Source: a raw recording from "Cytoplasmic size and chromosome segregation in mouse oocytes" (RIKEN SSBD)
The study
Chromosome segregation in oocyte meiosis is error prone, and oocytes are unusually large cells. The authors artificially halve or double the cytoplasm of mouse oocytes, film controls alongside, and ask whether cytoplasmic size affects the acentrosomal spindle and the chromosomes.

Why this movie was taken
It is one of many live confocal recordings of oocytes in meiosis I collected for that comparison; nobody chose it for what it shows. Whether this oocyte is halved, doubled or control was not recorded, nor was the stage at the first frame. Left panel: fluorescence, maximum projection of 11 planes 4 µm apart, so depth is lost. Green (EGFP) is probably spindle microtubules and magenta (mCherry) probably chromosomes; both are inferred. Right panel: transmitted light, middle plane only. Field 53 µm, 0.119 µm per pixel; 200 frames about 5.03 min apart, 0 to 1000 min. 26 frames are missing and black. Whole-field jumps are probably the microscope re-centring. Images are smoothed, with gamma 0.8 and fixed contrast per channel, so a weak channel may show mostly background; bleaching is uncorrected.

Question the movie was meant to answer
How do the spindle and chromosomes behave over time during meiosis I, and does this depend on cytoplasmic size?

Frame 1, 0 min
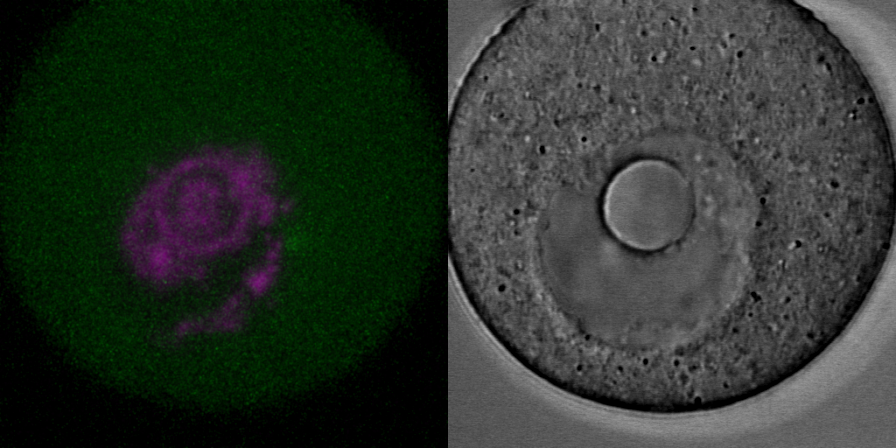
This is a mouse oocyte still in prophase I arrest, its nucleus (the germinal vesicle) intact. On resuming meiosis, oocytes normally activate CDK1 and dissolve the nuclear envelope, and their 20 bivalents condense. With no centrioles, many microtubule-organising centres (MTOCs) and chromosome-driven nucleation build a microtubule ball that slowly becomes bipolar. Bivalents then align, homologues separate, and one set goes into a small polar body. The experiment asks whether cytoplasmic volume, which sets the supply of spindle components and the dilution of nuclear contents and checkpoint signals, alters the speed or fidelity of this sequence.

In transmitted light the germinal vesicle, about 25 µm wide, excludes the granular cytoplasm and holds one large, smooth nucleolus. The presumed chromosome marker outlines this nucleolus and forms clumps and strands elsewhere, some apparently along the nuclear edge, so chromatin has not condensed into separate bivalents. Chromatin around the nucleolus is typical of fully grown, largely transcriptionally silent oocytes. The presumed microtubule reporter is diffuse, with no spindle; one faint focus beside the nucleus may be an MTOC. The cell is only about 53 µm across, against 70–80 µm for typical full-grown oocytes, so it was probably halved, though the records do not confirm that.

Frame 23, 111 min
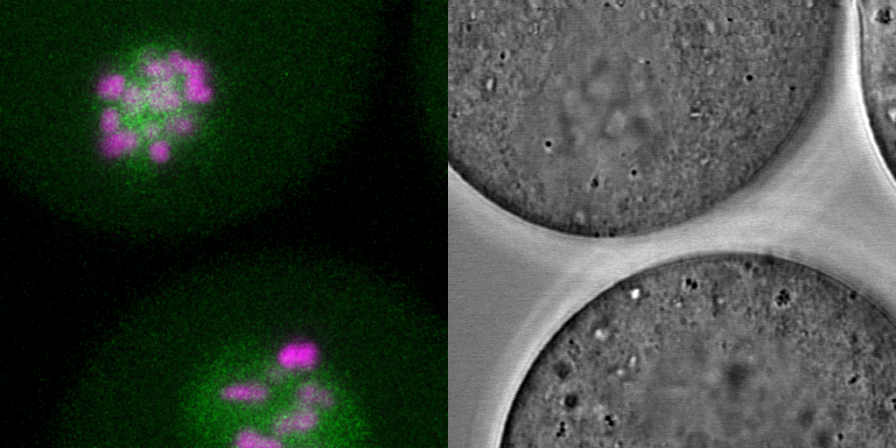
The oocyte has resumed meiosis and is in early prometaphase I, its microtubules now gathered around the chromosomes. The germinal vesicle was intact at 20 min; by 25 min its edge was ragged while the nucleolus lingered, and by 30 min both were gone, as expected from rising CDK1 activity. Chromatin condensed into bright threads by 35–40 min and drew together, yet the presumed microtubule reporter stayed diffuse through 50 min, so envelope loss alone did not immediately build a spindle.

Microtubules first show by 60 min as a cloud around the clumped chromosomes, about half an hour after breakdown, probably nucleated by MTOCs and chromatin-generated Ran-GTP. The chromosome cluster is elongated at first, about 17 by 9 µm at 70 min, and has now rounded to about 15 by 12 µm, with many chromosomes around the edge of a microtubule mass with no clear poles. In other mouse oocytes, the growing ball pushes bivalents to its surface before bipolarity; that probably explains this arrangement, though projection hides depth.

A neighbouring oocyte now in view has a broader microtubule cloud and more scattered chromosomes, some elongated. Cytoplasmic size or timing could explain this, but neither is known.

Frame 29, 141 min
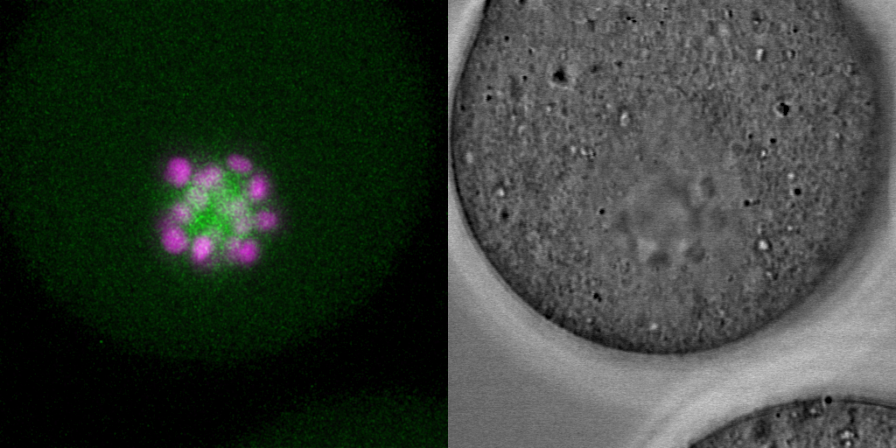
The oocyte is still in prometaphase I, and its chromosomes are becoming more evenly spaced around a microtubule mass that still has no poles. The bright cluster on one side of the mass at 111 min persists until 131 min, then resolves into separate bodies by 136 min. Rounded chromosomes now form a rough ring about 14 µm across, with dimmer ones overlying its middle. Kinesin motors on chromosome arms and early, unstable kinetochore contacts probably spread them along the microtubules.

The overall width has barely changed, but the presumed microtubule reporter looks more concentrated inside the ring, so microtubules are probably being reorganised without the structure elongating. In other mouse oocytes, bivalents gather into a "prometaphase belt" as bipolarity develops. This could be that belt seen end-on, or still a shell over a ball; projection cannot separate them.

The assembly stays about 16 µm from the nearest cortex, so migration has not visibly begun. The cell outline measures about 52 µm, consistent with the earlier size estimate.

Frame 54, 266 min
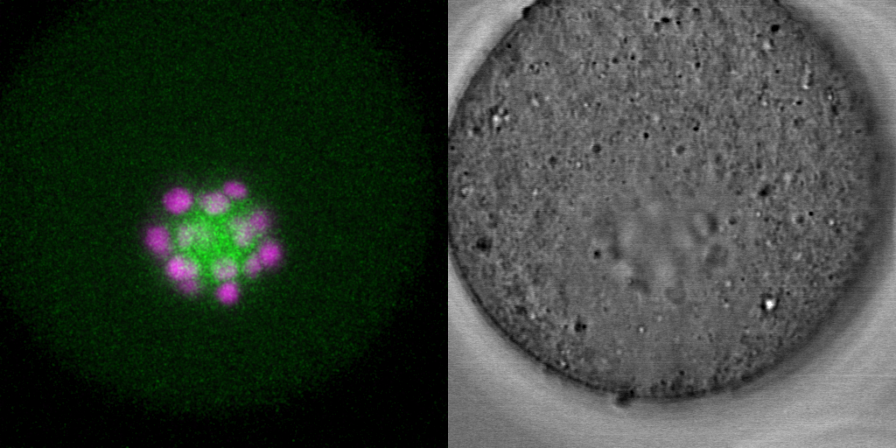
The oocyte has spent these two hours reinforcing its meiosis I spindle, without any sign of anaphase. The presumed microtubule reporter brightens gradually inside the ring, so polymer is probably accumulating or bundling there, perhaps as kinetochore fibres stabilise. The chromosome ring widens modestly, from about 13–14 to 15–16 µm, and its members keep shifting position, which fits chromosomes still held by dynamic attachments.

No poles appear, yet the oocyte is now nearly four hours past envelope breakdown, when many mouse oocytes already have a bipolar spindle. Assembly could be delayed, but the chromosome-poor centre favours a belt or loose plate viewed along the spindle axis. The rounded chromosomes also fit bivalents stretched toward the viewer, although a shell remains possible.

The ring stays about 17–19 µm from the nearest visible cortex, so it has not migrated sideways; movement along the viewing axis would be hidden.

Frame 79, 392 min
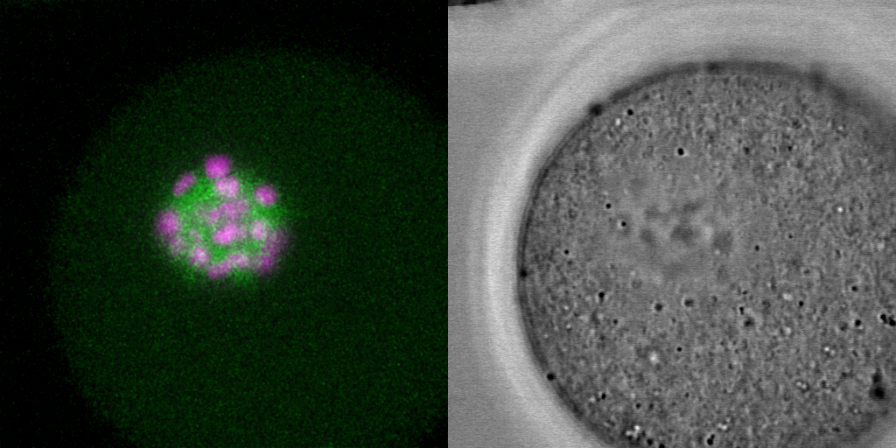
The oocyte's meiosis I spindle has shown itself to be elongated, with most chromosomes around its middle, and anaphase has not visibly begun about six hours after envelope breakdown. The chromosomes still ring the microtubules at 286 min. From 312 min the mass swings into a side view, and by 317–327 min it is a barrel about 18 µm long and 11 µm wide, with chromosomes around its waist and a few near its ends. So quick a change fits the turning of an already elongated spindle better than new growth, and supports the earlier reading of a prometaphase belt seen near end-on. By 342–352 min a loose band crosses the barrel with microtubules on both sides, although its ends are broad, without sharp poles. One chromosome lies beyond one end at 352 min, perhaps not yet stably bi-oriented.

By 392 min the assembly looks round again, about 13 µm across, with chromosomes over its middle. The spindle or the whole oocyte probably turned, though unstable alignment is possible.

In projection the spindle centre lies about 5 µm off the cell centre at 286 min, 1–2 µm at 312–357 min and 8 µm at 392 min; rolling could cause this, so migration is unproven.

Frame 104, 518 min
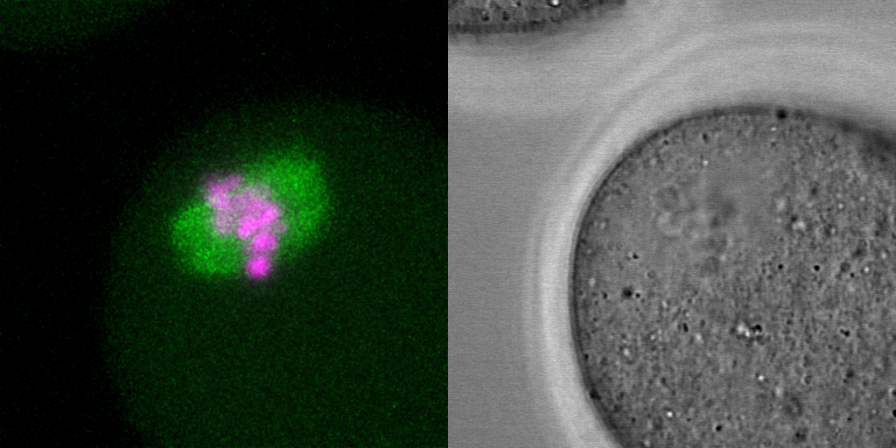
The oocyte now clearly has a bipolar meiosis I spindle, with its chromosomes gathering into a metaphase-like plate. Until 452 min they still formed a ring with others across its middle, usually with an outlier at the edge. By 503 min they form a band across a barrel with microtubules on both sides and a few chromosomes at the band's edges, and by 518 min the band is more compact. The ring was therefore probably a belt seen near end-on, and the spindle or oocyte has turned. The barrel is about 19–20 µm long, little more than the 18 µm seen at 317–327 min, so most of the change is orientation and any elongation since then is slight. Its broad ends fit poles built from MTOC clusters rather than centrosomes.

The band is uneven and one end protrudes, so alignment may be incomplete. No homologues have visibly separated about eight hours after envelope breakdown.

The spindle centre has moved from about 8 µm off the cell centre at 392 min to 12 µm at 452 min and 13–15 µm now, leaving it about 12 µm from the nearest visible cortex. That steady shift supports actin-driven migration, although rolling could contribute. The spindle lies nearly parallel to that cortex, not yet pole-first.

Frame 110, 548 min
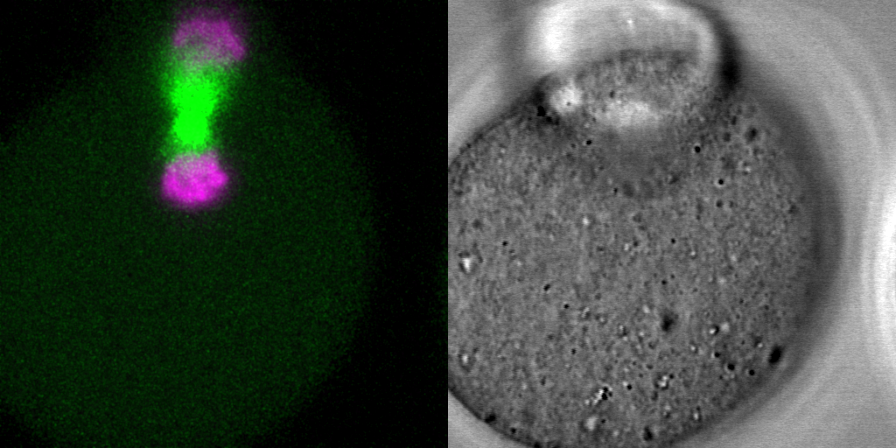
The oocyte has gone through anaphase I and is pinching off a polar body, with cytokinesis still incomplete. The chromosomes hold their band until 523 min, then become smaller, more numerous bodies spread along the spindle by 528 min. This places anaphase onset about eight hours after envelope breakdown, presumably when APC/C-activated separase cleaved arm cohesin. Two sets lie roughly 9 µm apart at 533 min and 16 µm by 543 min. They measure only about 16.5 µm apart now, but the spindle has swung to a new orientation, so tilt may hide some separation.

The cortex bulges beside the spindle by 533 min, and by 543 min the spindle points into a large protrusion. A spindle parallel to the cortex at anaphase onset has therefore probably rotated during segregation, a route proposed for mouse meiosis I but disputed (PMC6168559). Its midzone is now dense and about 4.5 µm wide at the waist, consistent with microtubule bundling and furrow squeezing.

The compact inner set shows no obvious laggard, but chromosomes cannot be counted. The protrusion is about 22 µm wide, roughly 0.42 of the oocyte's starting diameter. Control mouse oocytes give a polar-body ratio of 0.41–0.43 (PMC7341875), so it is not unusually large for this cell.

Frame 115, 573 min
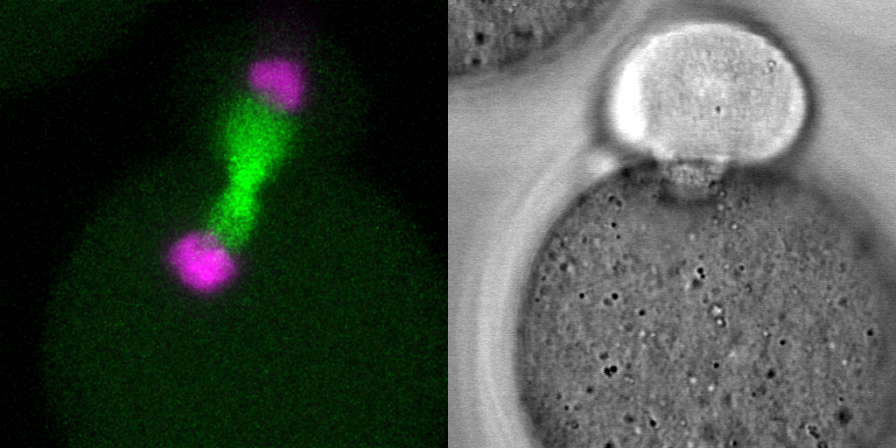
The oocyte is in late anaphase or telophase I, and its polar body is now well delimited but still linked to it by spindle microtubules. The two homologue sets are still moving apart, from about 16.5 to 20 µm by 553 min and then more slowly to about 23 µm, which fits continued elongation of the central spindle, although tilting into the image plane could account for the first jump.

The actomyosin ring is probably squeezing the midzone: its waist narrows from about 4.5 to 3 µm by 558 min, then hardly changes. Dense bundles persist there, as in an early midbody, so abscission has not visibly occurred. Outside the waist the presumed microtubule reporter fades, probably from depolymerisation, though bleaching may contribute.

The polar body rounds up, about 22–23 µm wide; it lies out of the transmitted-light focal plane, so its granule content cannot be judged here. Both chromosome sets remain compact, with no nuclei or obvious laggards. The spindle now lies obliquely across the neck, perhaps because the cells are turning.

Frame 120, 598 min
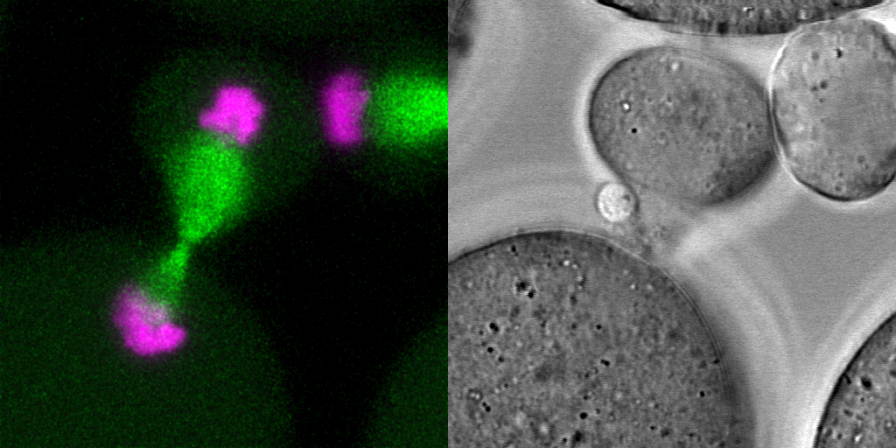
The oocyte is completing cytokinesis: after a pause near 3 µm, the ring constricts again and draws the neck into a thin microtubule bridge. The waist shrinks to about 2 µm by 588 min and then changes little. The bridge stays continuous, so abscission is not visible. Its dense core probably consists of PRC1-bundled microtubules compacting into a midbody, while those on the polar-body side remain a broad cone.

The chromosome sets move from 23 to about 27–28 µm apart by 583–588 min, then hold. The polar body comes into focus and a gap opens beneath it, so tilting or passive pulling could explain this as well as spindle elongation. In focus it contains scattered granules, clearly sparser than in the oocyte, so larger organelles were probably partly kept out of it.

The oocyte's set curves into a cup around the spindle end. Both sets stay condensed without visible nuclei, as expected when oocytes pass directly to meiosis II. A neighbouring body, with chromosomes at one end of a microtubule array, is probably also dividing.

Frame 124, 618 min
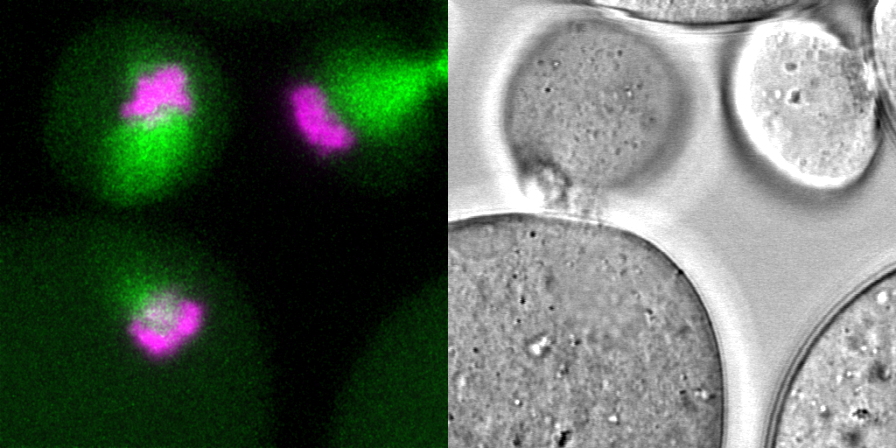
The oocyte is losing its last visible microtubule link to the polar body, so cytokinesis is nearly or fully complete about 90 min after anaphase onset. The bridge thins and dims through 608 min, and by 613 min it has broken. The membrane neck is unresolved and the bridge could have left the imaged depth, so this suggests abscission without proving it.

The central spindle comes apart asymmetrically. On the oocyte side the presumed microtubule reporter fades to a haze, while the polar body keeps a dense mass that rounds from a cone into a blunt dome. The polar body perhaps inherited most of the bundles, or disassembles them more slowly. The chromosome sets stay about 27–28 µm apart, so elongation is over.

The oocyte's chromosomes remain a condensed cup, with weak microtubule signal in its hollow. This could be remnant or early meiosis II assembly; no new bipolar spindle is visible. The neighbour's array now tapers to a bright point, supporting the reading that it too is dividing.

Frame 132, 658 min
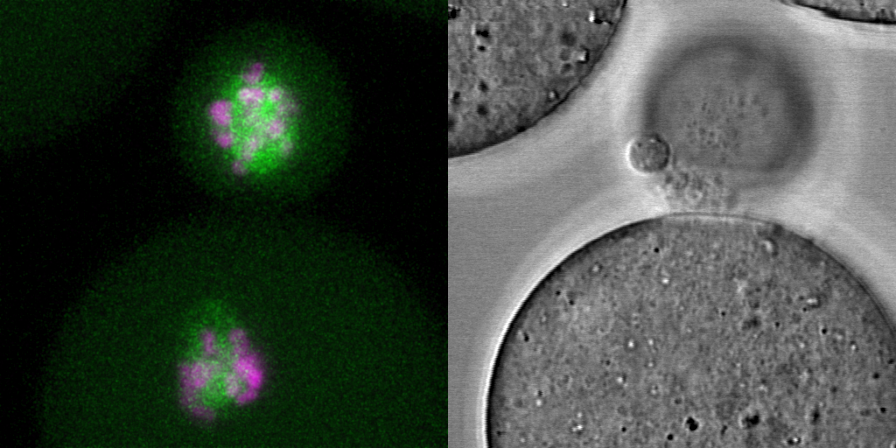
The oocyte has gone directly into meiosis II, and its polar body appears to be attempting the same. In the oocyte, the condensed cup opens by 623 min into a ring of separate bodies, presumably sister-chromatid pairs, around microtubules. This favours the signal in the cup's hollow being early meiosis II assembly. By 633–638 min it is a blunt barrel about 16–17 µm long, so two-ended organisation appears within about 25 min of bridge loss, far faster than in meiosis I. In other work, meiosis II cytoplasm carries more Prc1 and other factors that allow bipolarity without kinetochores (PMC7253481), which could help. Chromosomes lie along its sides rather than in a plate, indicating prometaphase II.

By 658 min the assembly looks rounder and about 18 µm from the cortex facing the polar body, against 5–6 µm at 638 min. Oocyte rolling probably explains this better than inward migration or lost bipolarity.

In the polar body, the leftover midzone dome disperses while chromosomes scatter around a new microtubule mass about 10–13 µm across, without clear poles. The polar body is an ordinary fraction of the cell, roughly 7% by volume, so the midzone tubulin it kept and shared M-phase kinase activity may be what allow this.

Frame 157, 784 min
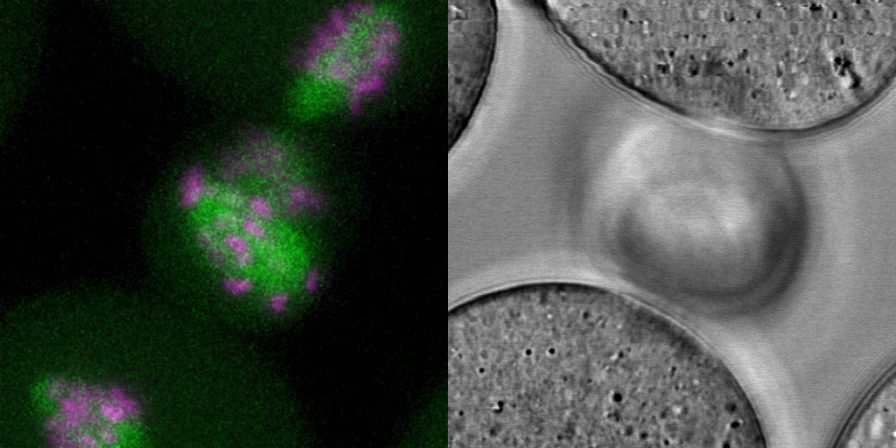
The polar body has built its own bipolar spindle, confirming the earlier suspicion that it entered a second division. Its microtubule mass lengthens from about 13 to 18 µm by 668 min, then keeps that length. Many chromosomes collect around its middle, but several stay at or beyond the poles throughout, so alignment is incomplete. Anaphase is not visible.

The oocyte remains in meiosis II without visible sister separation. Its spindle alternates between cone, ring and barrel as the view changes. At 774–779 min microtubules flank a broad chromosome band, a loose and uneven one, and an outlier at 724–764 min suggests slow alignment. Normally Emi2 restrains APC/C and holds oocytes at metaphase II, but neither a tight plate nor arrest is shown, and at 784 min part of this spindle has already left the field.

A second oocyte, on the far side of the polar body, finishes its own meiosis I meanwhile. At 764–769 min its compact chromosomes are still joined by a microtubule bridge to a small cell that overlaps the polar body in projection; by 779 min the bridge is gone and both chromosome sets have loosened. The fainter chromatin over the polar body at 784 min belongs to that small cell. This neighbour completed meiosis I about two and a half hours after the first oocyte.

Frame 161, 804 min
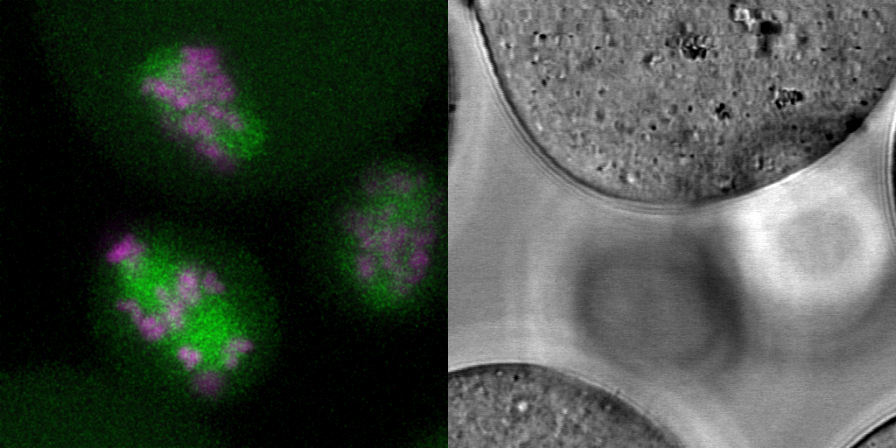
The neighbouring oocyte now has a new two-ended spindle of its own, while the first oocyte's spindle slips out of view. In the neighbour, microtubules project from both ends of a broad chromosome mass by 789 min, within about 20 min of losing its bridge. This repeats the speed of meiosis II assembly seen in the first oocyte. Its assembly then appears tilted, probably because the cell rolls. The first oocyte's chromosomes sit at the edge of the field until 799 min and are gone by 804 min, so its alignment can no longer be followed.

The small cell that overlay the polar body slides out sideways by 799 min, carrying its own chromosomes scattered around a microtubule mass about 12 µm wide without clear poles. The two blur oppositely in transmitted light, which suggests different depths. It is the neighbour's polar body, judging from the bridge that joined them at 769 min, and it too is in an M-phase-like state.

The original polar body keeps its 17–19 µm spindle. Chromosomes still sit mid-spindle and near both poles, with no progressive separation, so this is persistent misalignment rather than anaphase. Faulty attachments could hold the checkpoint on, or it may have inherited enough Emi2–Mos activity to arrest.

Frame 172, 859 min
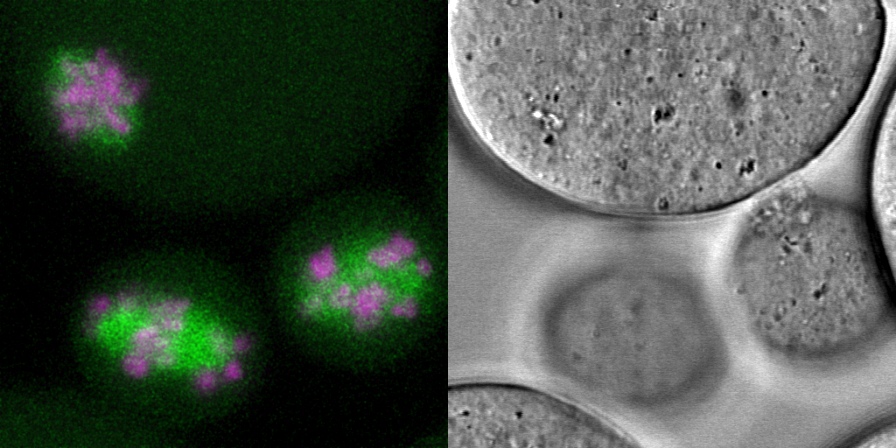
The neighbouring oocyte is aligning its meiosis II chromosomes; the first oocyte's spindle is out of view, so nothing more can be said about its progress. In the neighbour, microtubules flank a fairly compact band at 834–849 min, clearly tighter than at 789–804 min, about an hour after its bridge disappeared. Its sisters have not separated, as expected while Emi2 restrains APC/C, though so short a hold cannot show arrest. The rounder view at 859 min probably reflects tilting. Its spindle travels sideways but stays roughly 10 µm from the nearest visible cortex while the oocyte itself shifts and rolls, so this need not be active migration.

The original polar body keeps its 17–19 µm bipolar spindle, with chromosomes in the middle and near both poles and no furrow. Such persistent misalignment suggests faulty attachments that have not been corrected.

The neighbour's polar body comes into focus, so its brighter reporters mostly reflect depth. Its microtubule mass is now elongated, about 15 µm, perhaps becoming bipolar, but its chromosomes remain scattered in clumps. Vesicular material lies between it and its oocyte, possibly membrane fragments; its origin is unclear.

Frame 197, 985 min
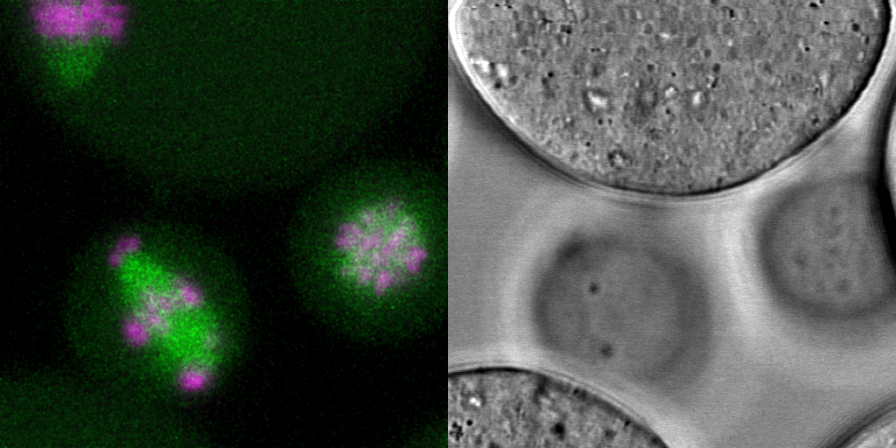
The neighbouring oocyte has tightened its meiosis II chromosomes into a true metaphase plate and is holding it. The uneven band condenses by 940–945 min into a straight plate about 13 µm long and 4–5 µm thick, with microtubules on both sides and no obvious outlier, so most kinetochores are probably bi-oriented. Its sisters are still together about 3.5 h after its bridge disappeared, which fits metaphase II arrest without proving it. At 985 min one half of the spindle has left the field.

The neighbour's polar body has become bipolar: by 889 min its chromosomes form a band across the middle of its microtubule mass, and at 925–970 min stragglers lie near the ends. Between these views it shows a rosette, as at 894, 935 and 985 min, which is probably the band seen end-on.

The original polar body keeps its 17–18 µm spindle, with a rough central band and chromosomes stranded at both poles. Their persistence for about three hours suggests mono-oriented attachments or poor congression, and the absence of anaphase fits an active checkpoint or inherited arrest. Small volume alone need not explain it: the neighbour's polar body, also small, gathered most of its chromosomes into a band, and polar bodies may inherit different components.

